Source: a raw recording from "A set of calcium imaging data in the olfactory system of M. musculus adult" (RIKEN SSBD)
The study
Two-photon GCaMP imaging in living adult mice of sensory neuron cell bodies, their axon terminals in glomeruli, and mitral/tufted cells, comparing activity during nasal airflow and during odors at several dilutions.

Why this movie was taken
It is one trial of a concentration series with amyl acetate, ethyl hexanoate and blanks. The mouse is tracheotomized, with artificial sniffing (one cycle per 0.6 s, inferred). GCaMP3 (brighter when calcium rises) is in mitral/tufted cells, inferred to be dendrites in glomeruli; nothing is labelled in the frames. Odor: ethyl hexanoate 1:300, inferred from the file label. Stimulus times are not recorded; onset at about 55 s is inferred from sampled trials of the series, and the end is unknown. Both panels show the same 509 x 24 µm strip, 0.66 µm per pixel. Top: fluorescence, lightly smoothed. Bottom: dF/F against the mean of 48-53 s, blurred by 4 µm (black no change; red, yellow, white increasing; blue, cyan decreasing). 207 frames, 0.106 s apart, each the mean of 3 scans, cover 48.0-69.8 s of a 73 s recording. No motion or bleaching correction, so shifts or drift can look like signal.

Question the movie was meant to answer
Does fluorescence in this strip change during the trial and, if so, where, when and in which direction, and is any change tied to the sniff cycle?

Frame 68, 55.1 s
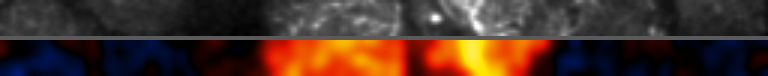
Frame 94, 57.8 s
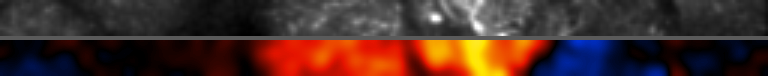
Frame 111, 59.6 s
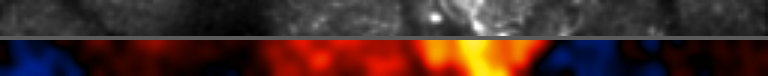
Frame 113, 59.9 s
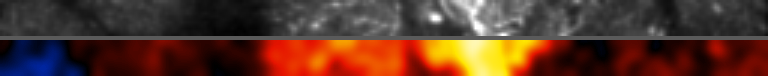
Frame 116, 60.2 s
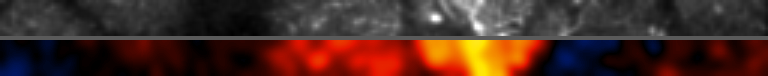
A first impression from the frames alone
Two glomeruli start equally strong, but only one loses its response sniff by sniff. Seen: the gap-side domain peaks near 110% at 55.6 s, then 96, 85, 68, about 60, 46 and 43%, while the process tuft returns to about 97-107% through 61.1 s. From the notes, single companion trials show a faster collapse at 1:100 and a weak response at 1:8100. Bleaching or a falling odor supply would not easily spare the neighbour. Inference: receptor-specific adaptation or block, presynaptic GABA-B feedback, or a glomerulus-specific shift in the balance of excitation and inhibition. A higher threshold combined with slowly falling odor could also contribute.

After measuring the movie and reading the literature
One glomerulus adapts while its neighbour keeps responding
In one mouse and one trial, a patch of the smell-processing brain region lost about two thirds of its response over ten sniffs of odor while the patch beside it kept responding; the first patch also lost more in the other three odor trials examined, for reasons these movies cannot show.

The cause of this effect is untested: the opened movies hold no axon terminals, drugs, odor trace or same-dilution repeats. What is seen comes from one pair of glomeruli in one mouse, one trial per condition.

At ethyl hexanoate 1:300, two neighbouring domains of mitral/tufted dendrites switch on at about 55 s and follow each 0.6 s sniff. The gap-side domain (A) peaks at 1.95 dF/F on the second sniff and at 0.70 on the tenth; the process tuft (B) stays at 1.30-1.38. Averaged over two sniffs, A keeps 36% and B 98%. The loss is uniform across A. Motion, saturation, repeated frames, display scaling and the three-scan averaging do not explain it. Two corrections: A starts higher than B, and it loses its maintained level more than its sniff rhythm.

A loses more than B in 4 of 4 odor trials, and not in the blank. B is steady in only 2 of 4; it keeps 79% at 1:8100 and 51% in amyl acetate. A falls faster at 1:100 than at 1:300, but its retention is not ordered by dose, because its small 1:8100 response also vanishes. In amyl acetate A falls below baseline and rebounds at 63-68 s; the other 3 odor trials show no comparable rebound. While silent at 1:100 and in amyl acetate, A also loses most of its airflow rhythm.

Reduced sensory drive to A is the best guess, at about even odds. Inhibition of A's dendrites is the strongest rival: other domains rise while A falls, and silenced dendrites would also lose the airflow rhythm. Falling odor supply is not ruled out at 1:300, as the first reader thought, because B is nearly as large at 1:8100. It explains 1:100 poorly, where A is silent while B continues.

The source paper was not found, and the record does not mention adaptation. The phenomenon is known. Moran et al. report strongly adapting and barely adapting glomerulus-odor pairs in one field under artificial inhalation. Conway et al. trace a collapse with undershoot and rebound to sensory neurons. Both highlight the most sensitive glomerulus; here the less sensitive of the pair adapts more, in 3 of 3 ethyl hexanoate dilutions. From one pair this is a lead, to be tested in more pairs and against the dataset's axon-terminal recordings.

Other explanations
1. Inhibition of A's dendrites, local or from other glomeruli. For: A goes below baseline in 2 of 4 trials, other domains rise as A falls, and A also declines at 1:8100 where it is weakly driven. Against: Moran et al. found M/T suppression nearly always matched by reduced glutamate input; Conway et al. saw the decay in axon terminals. Storace and Cohen found output adaptation with relatively stable input for repeated odor. About 25%; no test here separates it from the main explanation.

2. Falling odor supply plus a higher threshold in A. Not excluded at 1:300: B is nearly as large at 1:8100 (max 1.42) as at 1:300 (1.38), so it would hide a large fall. Loss at 1:8100 in both A and B fits it. Against: at 1:100 A is below baseline by about 57.5 s while B holds to 64 s, and other domains rise. About 12%; needs an odor trace.

3. Presynaptic GABA-B/D2 feedback. Untested here; Conway et al. still saw adaptation under both blockers. About 8%.

4. Ceiling in B hiding real adaptation; may coexist with any of these. For: B varies little over 81-fold dilution. Against an indicator ceiling: B reaches 1.65 in amyl acetate and still follows each sniff. A ceiling of sensory input or firing remains possible.

5. Motion, focus, bleaching, display or excerpting. Under 3%. Each frame averages 3 scans (0.106 s against a 0.6 s sniff), which smooths peaks equally in A and B and cannot create a decay in one only. The strip is a single 24 um plane, so parts of each glomerulus are unseen. Only 48.0-69.8 s of 73 s is included, so a later rebound could be missed. Smoothing mixes only the edges; the loss is uniform inside A.

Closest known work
NEAREST: PMC8059884 (Moran et al. 2021; opened). Same: artificial 2 Hz inhalation; in one field, some glomerulus-odor pairs adapt strongly as concentration rises while others barely adapt. Different: glutamate sensor on M/T dendrites, 4 s odor, 10-fold range; their awake example has the most sensitive glomerulus adapting. Left as new: only that, for ethyl hexanoate, the less sensitive of one pair adapts.

PMC11633753 (Conway et al. 2024; opened). Same: mouse M/T glomerular GCaMP; with rising ester concentration one glomerulus switches from sustained to rapidly adapting, with undershoot, smaller peak at the strong dose and delayed rebound; decay also in axon terminals and under GABA-B/D2 block. Different: the adapting glomerulus is the most odor-sensitive; GCaMP6f, ethyl tiglate. There the weak dose is sustained, whereas here A also loses its small response at 1:8100.

PMC8474650 (Storace & Cohen 2021; opened). Same: M/T adaptation with heterogeneous glomeruli. Different: repeated presentations, input relatively stable.

PMC11908152 (Subramanian et al. 2025; opened). Non-monotonic M/T glomeruli; the authors say theirs is not rapid adaptation.

PMC4672005 (opened). Adaptation over sniffs resembles lower concentration in M/T cells.

PMC7198493 (opened). Sensory neurons silenced by sustained depolarization, mainly in OMP knockouts.

PMC4585128 (abstract only). Habituation after 30 s odor reflects reduced peripheral input.

PMC6666444 (Lecoq et al. 2009). Attempted, not in the open collection; title only.

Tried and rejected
Motion, focus, bleaching, saturation, repeated frames: none accounts for it. Edge or subregion effect: uniform in A and in B's subregions. Display gamma and black level: no material effect. Depolarization block at 1:300: expected rebound not seen to 69.8 s. The first reader's claim that a spared neighbour rules out falling odor supply: rejected, since B is nearly as large at 1:8100. My first version's claim that A's loss grows with dose: narrowed, because A also loses its small response at 1:8100 (0.15 to 0.00); only speed of decay at 1:100 against 1:300 supports it. My first version's view that B is near an indicator ceiling: weakened, since B reaches 1.65 in amyl acetate. A last search on glomerulus-specific decline was refused, so the literature check is incomplete.

